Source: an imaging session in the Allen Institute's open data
# A motor cortex neuron fetches water faster by recovering from a quiet start

One neuron near the surface of a mouse's motor cortex was given control of a water spout. For the first seven trials it rarely burst, and the spout crept in. Two other cells, almost silent minutes earlier, were intensely active instead. Then those two quietened and a fourth cell switched on. Over the following trials the controlling neuron grew more active, and the time needed to fetch the spout dropped from about six seconds to two and a half.

This looks like learning to turn a neuron up. Yet averaged over the task, the neuron was about as active as it had been at rest, and its bursts never came to follow the signal that started each trial. What organised this circuit most reliably was collecting the reward, which brought a peak, a lull and a restart. In this one session, the improvement seems to have been largely a return to a level the neuron already had.

## The circuit and the task

Neurons in the upper layers of motor cortex combine sensory and thalamic input with input from each other, and pass the result to the deeper cells that project out of the cortex. It is usually hard to know what any one of them does for behaviour. A brain-computer interface settles this by decree: one cell, the conditioned neuron, moves the spout, and the rest of the brain must find a way to drive it.

Daie and colleagues have described this task across many mice (bioRxiv preprint, 2026, PMC12991118). Each day they chose a new neuron, deliberately one that was already active but responded weakly to the start of a trial. Its activity roughly doubled within 40 trials, while most surrounding cells changed little.

Here, calcium signals were followed in 22 hand-picked cells about 100 micrometres deep in the primary motor cortex of a head-fixed, six-month-old female mouse. She carried a genetic calcium indicator aimed at glutamatergic neurons of the VGLUT2 lineage, but had also received a viral indicator that labels neurons generally. The cells are probably mostly excitatory, though their type is unconfirmed.

About three minutes of rest were followed by 79 trials in 11 minutes. Each trial began with the spout withdrawing and a tone sounding. The further the conditioned neuron brightened past a low threshold, the faster the spout came back, with a lag of about a third of a second. If it travelled 6 millimetres within 10 seconds, a lick released water. This happened on 67 trials. The task was made harder twice: near trial 22 the same activity gave only 60% of the original speed, and near trial 57 only a third.

Activity is given as percent above each cell's baseline fluorescence, and changes in it as percentage points. A burst is an episode exceeding 60%. The conditioned neuron produced 93 bursts, typically lasting 1.3 seconds. Its signal alone, passed through the rule for moving the spout, reproduces the outcome of 78 of the 79 trials.

## The circuit changed pattern after seven trials

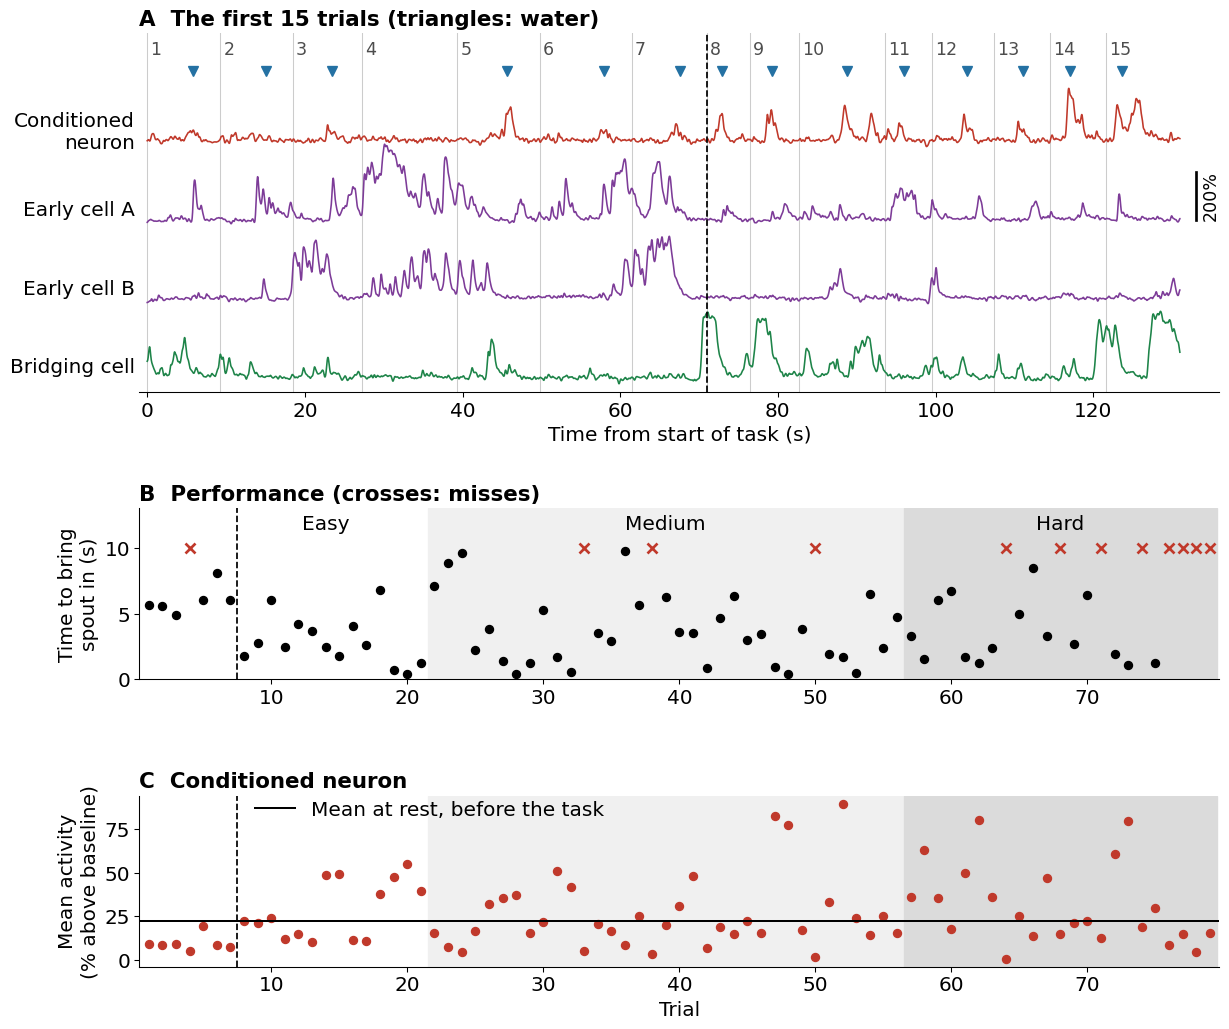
During trials 1 to 7 the conditioned neuron averaged 9% above baseline, against 22% at rest. The easy setting still let six of these trials succeed, but none took less than 4.9 seconds. In trials 8 to 21, at the same setting, the neuron averaged 29%. Its burst rate went from 2.5 to 9.2 per minute, every trial succeeded, and the median time fell from 6.0 to 2.5 seconds. An improvement this large is rare when the trials are put in random order (p = 0.004), but a steady gain fits the times about as well as a sudden step.

The cortex was not simply sluggish at first. The other 21 cells averaged 20% before trial 8 and 21% after it. What changed was which cells were active. Two of them, called the early cells here, spent 35% and 28% of the first seven trials in bursts. At rest they had spent only 4% and 1% of the time that way, and in trials 8 to 21 they fell back to 9% and 6%. Another neuron, the bridging cell, did the opposite. It produced its first large, sustained burst of the task just before trial 8, and its mean rose from 16% to 55%.

The conditioned neuron changed more slowly, averaging 19% in trials 8 to 13 and 38%, above its resting mean, in trials 14 to 21. It had also been nearly as quiet for one equally long stretch at rest, so its quiet start need not have been imposed by the task.

The quick handover among the other three cells suggests a change in the input to this patch of cortex, such as a different posture, movement or intention. One guess is that the mouse began with a strategy that had worked for another neuron on another day. Her training history was not available to test this.

## When the early cells returned, the conditioned neuron tended to stay quiet

The early cells stood out in the first seven trials, so the remaining 72 offer an independent test of what they mean. Consider moments when the spout was still out and the conditioned neuron was quiet. If the early pair was also quiet, a burst followed within 1.5 seconds 28% of the time. If the pair was active, a burst followed only 14% of the time (p = 0.03 against time-shifted activity). The gap remained after allowing for time within the trial and within the session.

Just after the task first became harder, trials 22 to 24 took between 7 and 10 seconds and the conditioned neuron faded. Both early cells were strongly active again on the third of these trials, though silent on the first.

The opposition is weak. Moment by moment, each early cell correlated with the conditioned neuron at only about −0.1. Over whole trials, only one of the two reliably went with slow performance, and several misses passed with both nearly silent. They are unlikely to act as a direct brake. They may instead belong to a different action, one that occupies the circuit for several seconds and does not recruit the conditioned neuron.

## Harder settings drew out little extra activity

The conditioned neuron averaged 23% above baseline over the task and 22% at rest, though so short a rest leaves the difference uncertain by about 10 points. It burst 8.3 times a minute in the task and 7.1 times at rest. Across the easy, medium and hard stages its mean was 21%, 23% and 25%, while the activity above threshold needed for a given spout speed tripled. Because its baseline dimmed slightly, the raw brightness that moved the spout did not rise at all. After trial 7 there was no trend across trials (rank correlation 0.02).

One measure does look like steady learning. In the second before water, the neuron's activity grew from 57% to 66% to 98% across the three stages. But a harder setting guarantees some of this, because only larger bursts can finish the trial. Counting all bursts, rewarded or not, median peaks were 150%, 101% and 142%, with no trend over time. The rule was largely selecting from bursts the cell could already make.

There are hints of compensation. Bursts lasted longer in the hard stage, a median of 2.3 seconds against 1.1 in the medium stage, and the neuron held about 30% for that stage's first 19 trials. This was not enough. Success fell from 95% to 91% to 65%. On the last four trials the neuron sank to 11% and all four failed, perhaps because the mouse was sated or discouraged.

The rise from the first trials resembles the published increase in conditioned neurons. In this cell, though, the starting point lay below the resting level, so much of the rise was probably a recovery.

## The conditioned neuron did not learn to burst on cue

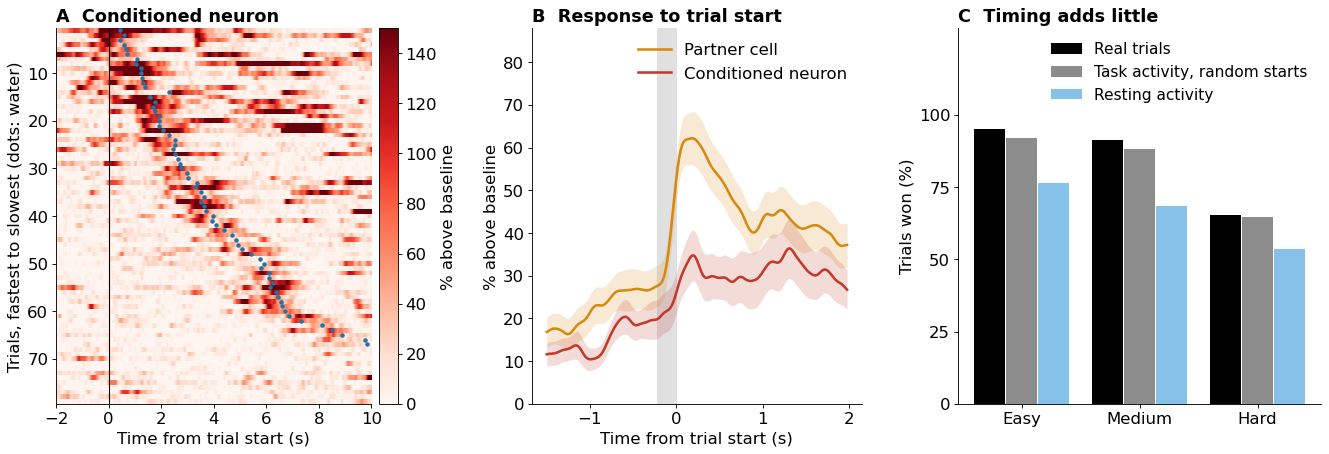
The efficient solution would be to burst as soon as a trial begins. The conditioned neuron rarely did. A burst began in the second around trial start on 13% of trials, and in 13% of randomly chosen seconds. Bursts did gather a little earlier, as the circuit restarted after the previous reward: one began in the second leading up to the tone on 25% of trials, and in the next second on only 8%. The typical successful trial was a wait of unpredictable length followed by a rush, with about 70% of the spout's steps in the last second.

Had the trials started at random moments, the same activity would have won about 65 rewards instead of 67. The mean trial would have lasted 5.0 seconds instead of 4.8, a difference within chance (p = 0.18). Timing relative to the cue thus added almost nothing. Even the neuron's resting activity would have won about 52, although the rest was too short to fix this closely (roughly 37 to 67).

The start of the trial did reach this circuit. Five of the 22 cells responded to it (the grey band in panel B spans the spout's withdrawal and the tone). The strongest was the cell most correlated with the conditioned neuron, called its partner here, which jumped by 32 points. The conditioned neuron rose by 11, usually too little to make a burst. The partner's jump was as large on trials that failed (30 points) as on those that succeeded (32).

Any route from the cue to the conditioned neuron thus stayed weak, as expected if the cell was chosen for that, and its response did not measurably grow. With ten seconds allowed and a burst arriving about every seven anyway, there may have been little pressure to strengthen it.

## Bursts were shared, and success added a second wave

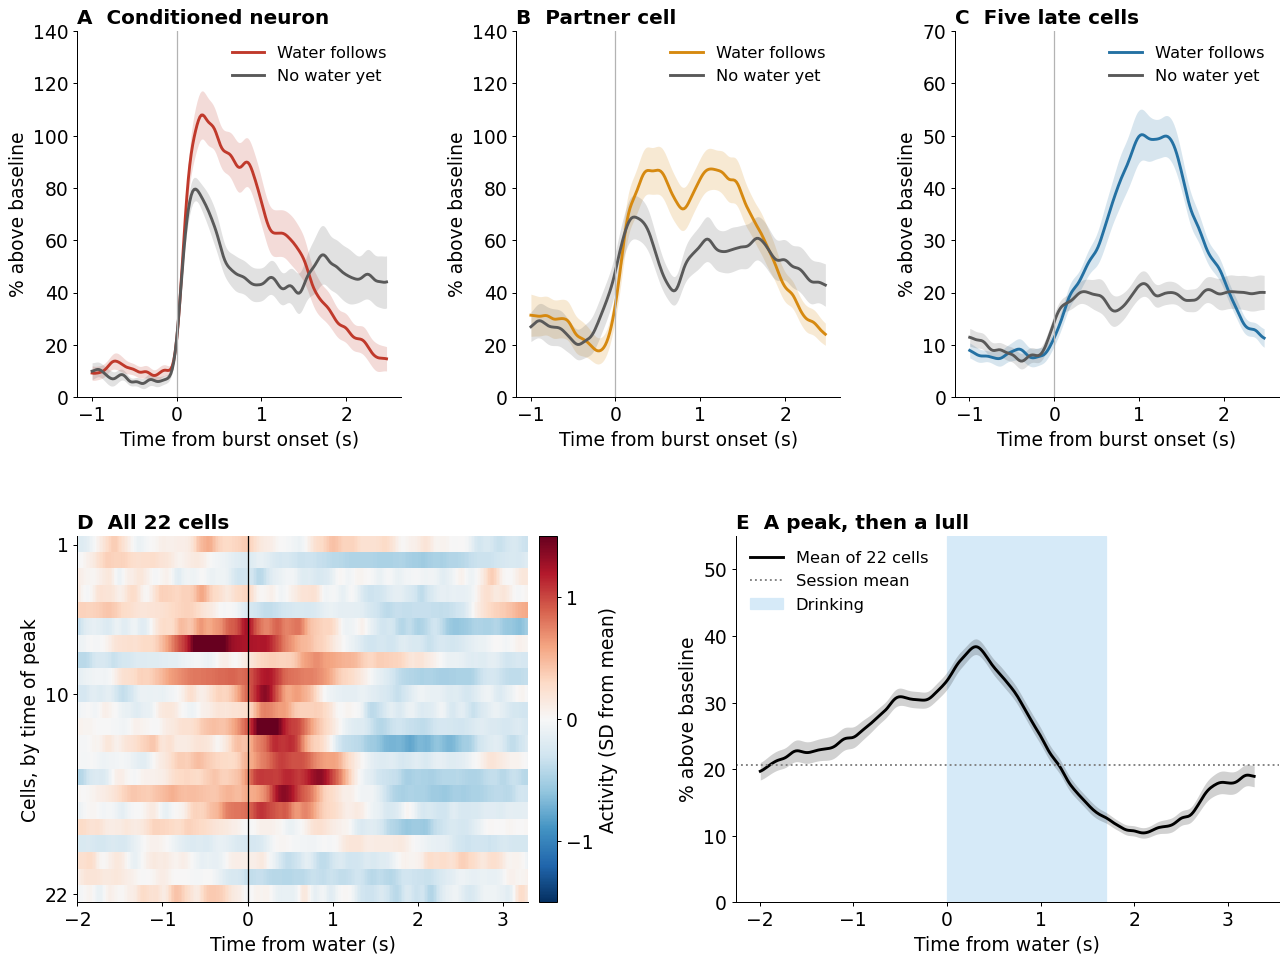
The conditioned neuron did not fire alone. When it began a burst, 13 of the other 21 cells rose too on average, nine of them by about 15 points or more. The partner rose by 40 points and reached half its height within about 50 milliseconds of the conditioned neuron, with no detectable leader. It rose just as much (37 points) during 25 bursts in which the spout stayed almost still, so it was not reacting to the spout. The two cells correlated at 0.25 at rest and 0.47 in the task. That increase could reflect shared task input and need not mean new synapses.

This first wave probably comes from a common input, plausibly one tied to a body movement. It did not fully dictate the conditioned neuron's firing: all the other cells together predicted only 26% of its variance in held-out stretches of the session.

Five late cells behaved differently. They reached half their height 0.5 to 0.7 seconds after burst onset, as the spout was closing in, and peaked after the water came. They rose by 40 points after the 35 bursts that promptly led to water, and by only 11 after 39 bursts that did not. The difference held for each of them after allowing for burst size. These cells follow the consequences of the burst more than the burst itself.

Water may not be essential to them. In 14 bouts of licking that brought no immediate reward, they gave about half their usual response (17 points against 36), though water followed about a third of these bouts within two seconds. They probably combine the spout's arrival, the start of licking and perhaps the water itself. Rewarding an individual burst is therefore an ambiguous lesson for the circuit: by the time water arrives, about 0.8 seconds after burst onset, many cells that had no effect on the spout are active too.

## Drinking ended in a lull across most cells

Twelve of the 22 cells were significantly above their own average in the first second after water (panel D, where the dark band ahead of the water is the conditioned neuron). The population peaked at 38% after 0.3 seconds. It then fell to 10% at 2.1 seconds, half its session mean. Fourteen cells were significantly below their own average in this lull, and the population dipped below its mean after 63 of the 67 rewards.

The fall began while the tongue was still working. At 1.3 seconds the mouse was licking seven times a second, yet activity was already below average. Because calcium signals trail spikes, firing must have dropped earlier still. As a group, these cells mark the approach and the start of drinking, and they do not keep pace with the licking that follows.

The shorter bouts of unrewarded licking left no lull: two seconds on, activity was 23%, against 12% after rewarded bouts. The brain shifted slightly at reward, but 60 to 70% of the swing from peak to lull remained after allowing for this. Five cells changed by no more than 3 points during the peak, which argues against a brightening of the whole image.

The simplest explanation is that the mouse stops her other movements to drink, and the input that drove these cells is withdrawn. Local inhibition could deepen the lull, but that was not measured.

## One cell bridged the gap between reward and the next trial

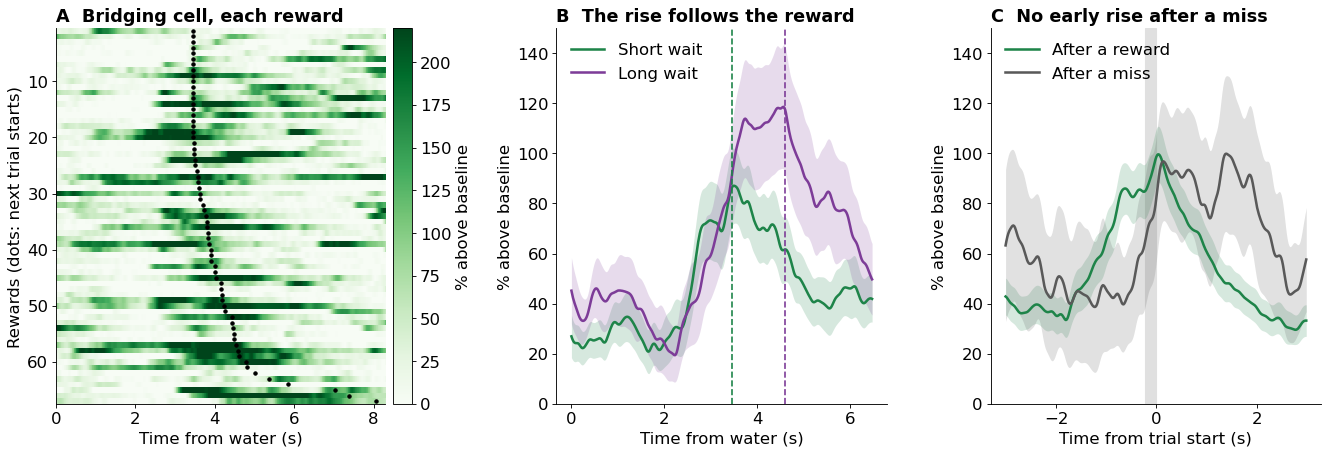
Five cells climbed out of the lull before the next trial began. The bridging cell was the strongest, rising by 49 points on average. The average looks like a ramp, but single trials show abrupt, sustained bursts. These began in 31 of the 67 intervals after a reward, typically 2.7 seconds after the water and about a second after drinking usually ended. They lasted a median of 3.3 seconds.

The cell made similar bursts almost as often at rest, with no water at all. What the task added was timing: 24 bursts began between 2.3 and 3.3 seconds after water, where chance would put 10. The wait from water to the next trial varied from 3.4 to 8 seconds, because the apparatus waited for the conditioned neuron to settle. The bridging cell started to rise at about the same time after the water whether the wait was short or long (dashed lines in panel B mark the median trial starts). On long waits it stayed high, and it declined once the trial began. Before the 11 trials that followed a miss, the early rise was absent (2 points against 49, p = 0.02), and the cell came on only around the cue.

Daie and colleagues found a population with a similar profile, active from reward until trial start. They likened it to the preparatory activity that precedes movements, and found that learning-related changes in connectivity were concentrated in it. The bridging cell may belong to it, but its arrival at trial 8 need not reflect learning. At rest, too, it was mostly quiet for the first 75 seconds and then switched on, from 14% to 55%.

Its influence on the next trial is uncertain. Trials took a median of 2.9 seconds when it was active beforehand and 4.8 when it was not. But this link was marginal given the number of cells examined, and it mostly vanished once the conditioned neuron's own activity was taken into account. That head start mattered more: in seven of the eight trials completed in under a second, the conditioned neuron was bursting before the spout withdrew. The bridging cell may signal readiness, or simply the mouse resuming a posture after drinking.

## What this session suggests

The measurements show a circuit that passed through a repeatable cycle, paced by the task: a shared burst, a wave at the spout's arrival, a lull, and a restart. The conditioned neuron set off each round while averaging roughly its resting level of activity. It was less likely to burst while two other cells were active.

One interpretation is that the mouse chose among patterns of activity she already had, and made less use of one that paid slowly. Earlier interface studies, summarised by Daie and colleagues, likewise found that fast learning largely preserves existing patterns, although their own results show that local connections can change too.

The evidence is 22 selected cells in one mouse over 11 minutes of task. Limb movement and arousal were not measured. The signals also include some light from surrounding tissue, and brain motion, which itself accompanies behaviour, tracked up to 15% of the conditioned neuron's variance and about a third of one other cell's. The smallest shared responses therefore deserve less trust than the large, cell-specific ones. Whether the change around trial 8 was a discovery or a spontaneous shift of state remains open.

